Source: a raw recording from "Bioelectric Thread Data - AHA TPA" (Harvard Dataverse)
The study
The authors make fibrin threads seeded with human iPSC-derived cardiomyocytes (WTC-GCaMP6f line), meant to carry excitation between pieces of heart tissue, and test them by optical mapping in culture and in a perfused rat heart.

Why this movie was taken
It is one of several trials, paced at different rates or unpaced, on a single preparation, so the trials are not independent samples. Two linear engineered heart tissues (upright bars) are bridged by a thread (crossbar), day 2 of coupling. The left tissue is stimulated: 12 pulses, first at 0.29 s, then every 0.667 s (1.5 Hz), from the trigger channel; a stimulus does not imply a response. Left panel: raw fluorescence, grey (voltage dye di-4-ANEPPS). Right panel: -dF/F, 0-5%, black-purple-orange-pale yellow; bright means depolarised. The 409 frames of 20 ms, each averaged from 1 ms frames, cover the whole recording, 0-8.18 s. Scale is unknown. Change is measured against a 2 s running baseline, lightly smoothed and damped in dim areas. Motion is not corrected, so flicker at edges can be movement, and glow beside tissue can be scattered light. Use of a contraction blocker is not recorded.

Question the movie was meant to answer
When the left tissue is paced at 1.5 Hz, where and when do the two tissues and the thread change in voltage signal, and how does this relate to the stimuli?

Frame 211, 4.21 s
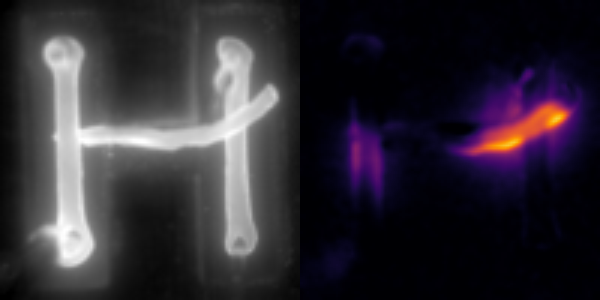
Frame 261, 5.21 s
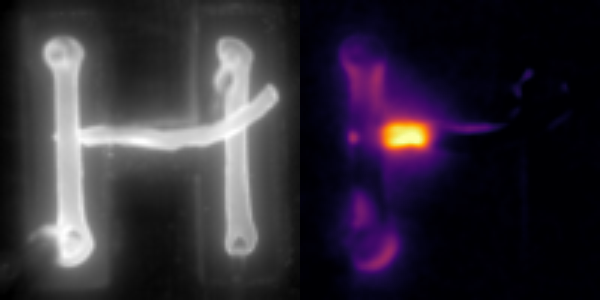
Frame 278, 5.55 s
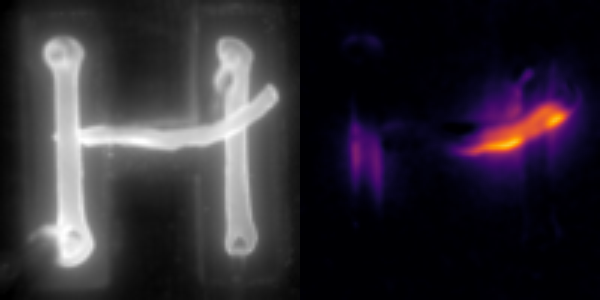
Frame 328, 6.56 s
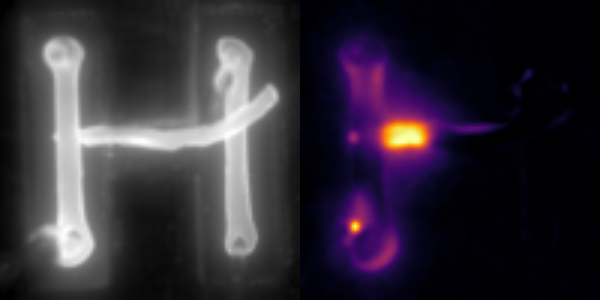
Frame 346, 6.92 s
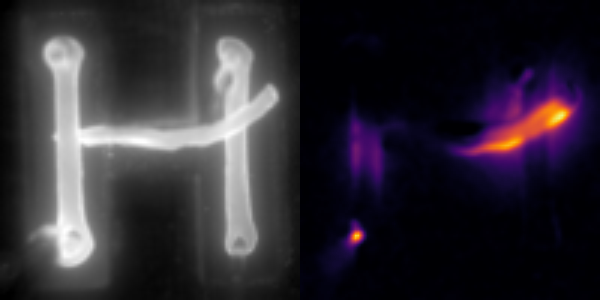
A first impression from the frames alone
The blocked wave meets thread cells that already look repolarised, so refractoriness must outlast the action potential or something else must block. Thread cells fire at about 5.09 s and look recovered by about 5.37 s. The next left wave reaches them near 5.55 s, and at 5.83 s, as it leaves the junction, they remain quiet nearly half a second after recovery. If this wave needed the usual 0.27 s charging time, the thread would have had to fire around 5.8 s, well after its optical recovery. Simple overlap with the previous action potential is therefore not enough. Candidates are post-repolarisation refractoriness (slow recovery of sodium or calcium current in partly depolarised immature cells), a brief left action potential that ends before the thread reaches threshold, or slow diastolic depolarisation that makes the thread excitable only late in its cycle.

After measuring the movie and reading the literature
Tissue-to-thread junction fails at alternate beats
At 1.5 beats per second only every second wave in the left tissue enters the thread, although the thread already looks electrically recovered; a single extra miss after a long rest hints that the junction is barely adequate, but slow recovery of the thread cells is not excluded.

The deciding tests, pacing the thread directly or recording its resting potential, cannot be made here, so the cause stays untested.

What is seen is clear. At 1.5 Hz the left tissue follows every stimulus, but the thread fires on alternate waves: 15 of 15 alternate waves fail and 17 of 18 waves due to conduct succeed, in three recordings of one preparation. At 1 Hz 16 of 16 conduct, and 7 of 7 unpaced. In the named cycle, thread cells beside the left tissue fire at 5.10 s and are half recovered at 5.32 s. The next wave passes the tissue rows beside them between 5.35 and 5.64 s, and they stay silent, at 0.3% against 4.5% when they fire. By the conducted beats, firing was due near 5.77 s, about 0.43 s after recovery (inference). Simple overlap with the last action potential is unlikely, as the reader said, though the front arrives just as recovery ends and projection could hide deeper cells.

Is refractoriness beyond the action potential enough? Almost all waves fit it: those arriving 0.22-0.28 s after the thread's upstroke fail, those at 0.68 s or later conduct. Slower travel in the thread at 1 Hz than at its longer 1.34 s interval also fits. One event does not. In movie 044 the delay grows from 0.388 to 0.427 s and the next wave fails, 0.91 s after the thread last fired. Elapsed rest alone did not decide that beat.

I therefore favour, at about even odds, a junction of low safety margin with memory of the last beat. The left wave is lower (about 10-17% in raw signal) and briefer at 1.5 than at 1 Hz. Several measurements weaken this. The dropped wave was no smaller than conducted waves. Blocked and conducted waves are alike in size. The longer total delay at 1.5 Hz is mostly slower travel in the left tissue; the junction step itself differs by only 0.01-0.03 s. Concealed penetration, or light or dye effects that drift within each record, could have caused the single extra miss.

The reader's interpretation is thus partly supported: overlap is insufficient, post-repolarisation refractoriness remains a live candidate, a brief source is a plausible contributor, and late diastolic excitability is untested. The dataset record does not report the block, and no paper was found. The behaviour is of a known kind: boundary delay and Wenckebach in the AV node (PMC10154624), alternating Wenckebach (PMC6393571), and 2:1 block in patterned stem-cell cardiomyocytes (PMC6610482). Only the setting is new.

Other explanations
Rough odds as main cause.

(a) Refractoriness of thread cells outlasting their action potential, alone. About 25%. For: 15 of 15 waves reaching the row below 0.22-0.28 s after the thread upstroke are blocked; 14 of 14 at 0.92-0.96 s (1.5 Hz) and 14 of 14 at 0.68-0.70 s (1 Hz) conduct. For: thread travel x30-x67 is slower at 1 Hz (0.28 s) than at 1.5 Hz pacing (0.25 s), where its rest is longer (1.34 s), as slow recovery would give. Against: one dropped beat at 0.91 s; unpaced travel is 0.27-0.31 s despite long rests (30 ms frames).

(b) Concealed penetration: a blocked wave partly excites the junction and impairs the next. About 15%. Would explain the extra miss in 044. Not visible here, not separable.

(c) Overlap with the thread's own action potential, perhaps in a deeper contact hidden by projection. About 5%. For: first arrival at 5.35 s nearly meets 50% recovery at 5.32 s. Against: the upper row is depolarised 5.64-5.87 s, and conducted beats fire the thread 0.12 s after that row.

(d) Left-tissue alternans. About 2%; amplitude and width do not favour conducted waves.

(e) Light, dye or pacing-time drift. Delay grows within each 1.5 Hz record and slightly at 1 Hz, and begins near 0.38 s each time at 1.5 Hz. May have caused the 044 drop; does not explain 2:1. About 2%.

(f) Display, clipping or motion artefact: under 1%.

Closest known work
Nearest: PMC10154624 (opened, selected passages): rabbit AV node, optical mapping with di-4-ANEPPS; step-delay at the atrium-to-node boundary grows (26 to 89 ms) until block, conduction beyond it is stable, and Wenckebach occurs at cycle lengths much longer than the node's refractory period. Same: delay and block at a boundary between excitable tissues. Differs: native node, much faster, far larger growth of delay.

PMC6393571 (opened in full): defines alternating Wenckebach periods as 2:1 block with growing delay ending in a higher degree of block. Same as 044; differs: one patient's ECG.

PMC12477673 (opened, passages): mini engineered heart tissues in rabbit heart, 2:1 to 4:1 coupling, one Wenckebach-like case. Differs: acute graft, field-effect coupling proposed; 2:1 in paced tissues ascribed to poor sodium-current recovery and refractoriness.

PMC6610482 (opened, passages): atrial-like hiPSC-cardiomyocytes in a narrow isthmus, delay and 2:1 block at 6-7 Hz, ascribed to source-sink mismatch with dispersed refractoriness. Differs: 2D, faster.

PMC5874259 (search result only, a check, not opened): source-sink mismatch and functional block.

Left as new: only the setting, an engineered tissue-to-thread junction at 1.5 Hz, and one alternating-Wenckebach-like ending.

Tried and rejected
- My first argument, that junction delay follows the left tissue's rate and not the thread's rest, is withdrawn: most of the extra delay is travel inside the left tissue.
- My statement that thread conduction shows full recovery is withdrawn: the 1 Hz travel time is longer, which fits slow recovery as well.
- Weaker source as cause of the dropped beat in 044: not seen in raw amplitude.
- Electrotonic foot in blocked waves: not distinguishable from scatter or motion.
- LT widths above the junction: inflated in conducted beats by thread glow, so not used to compare them.
- Could processing have made it? Running baseline: raw amplitudes give the same rate order. 20 ms averaging limits the junction-step difference. Projection: contact depth and site are unknown, so arrival time is uncertain by about 0.29 s (5.35-5.64 s), and a still-depolarised minority of cells at the contact could be hidden. None can make a ten-fold loss of thread signal on alternate waves, and records are whole, not excerpted.
- Unpaced delays: rough (30 ms frames).
- No record includes the change from one rate to another.

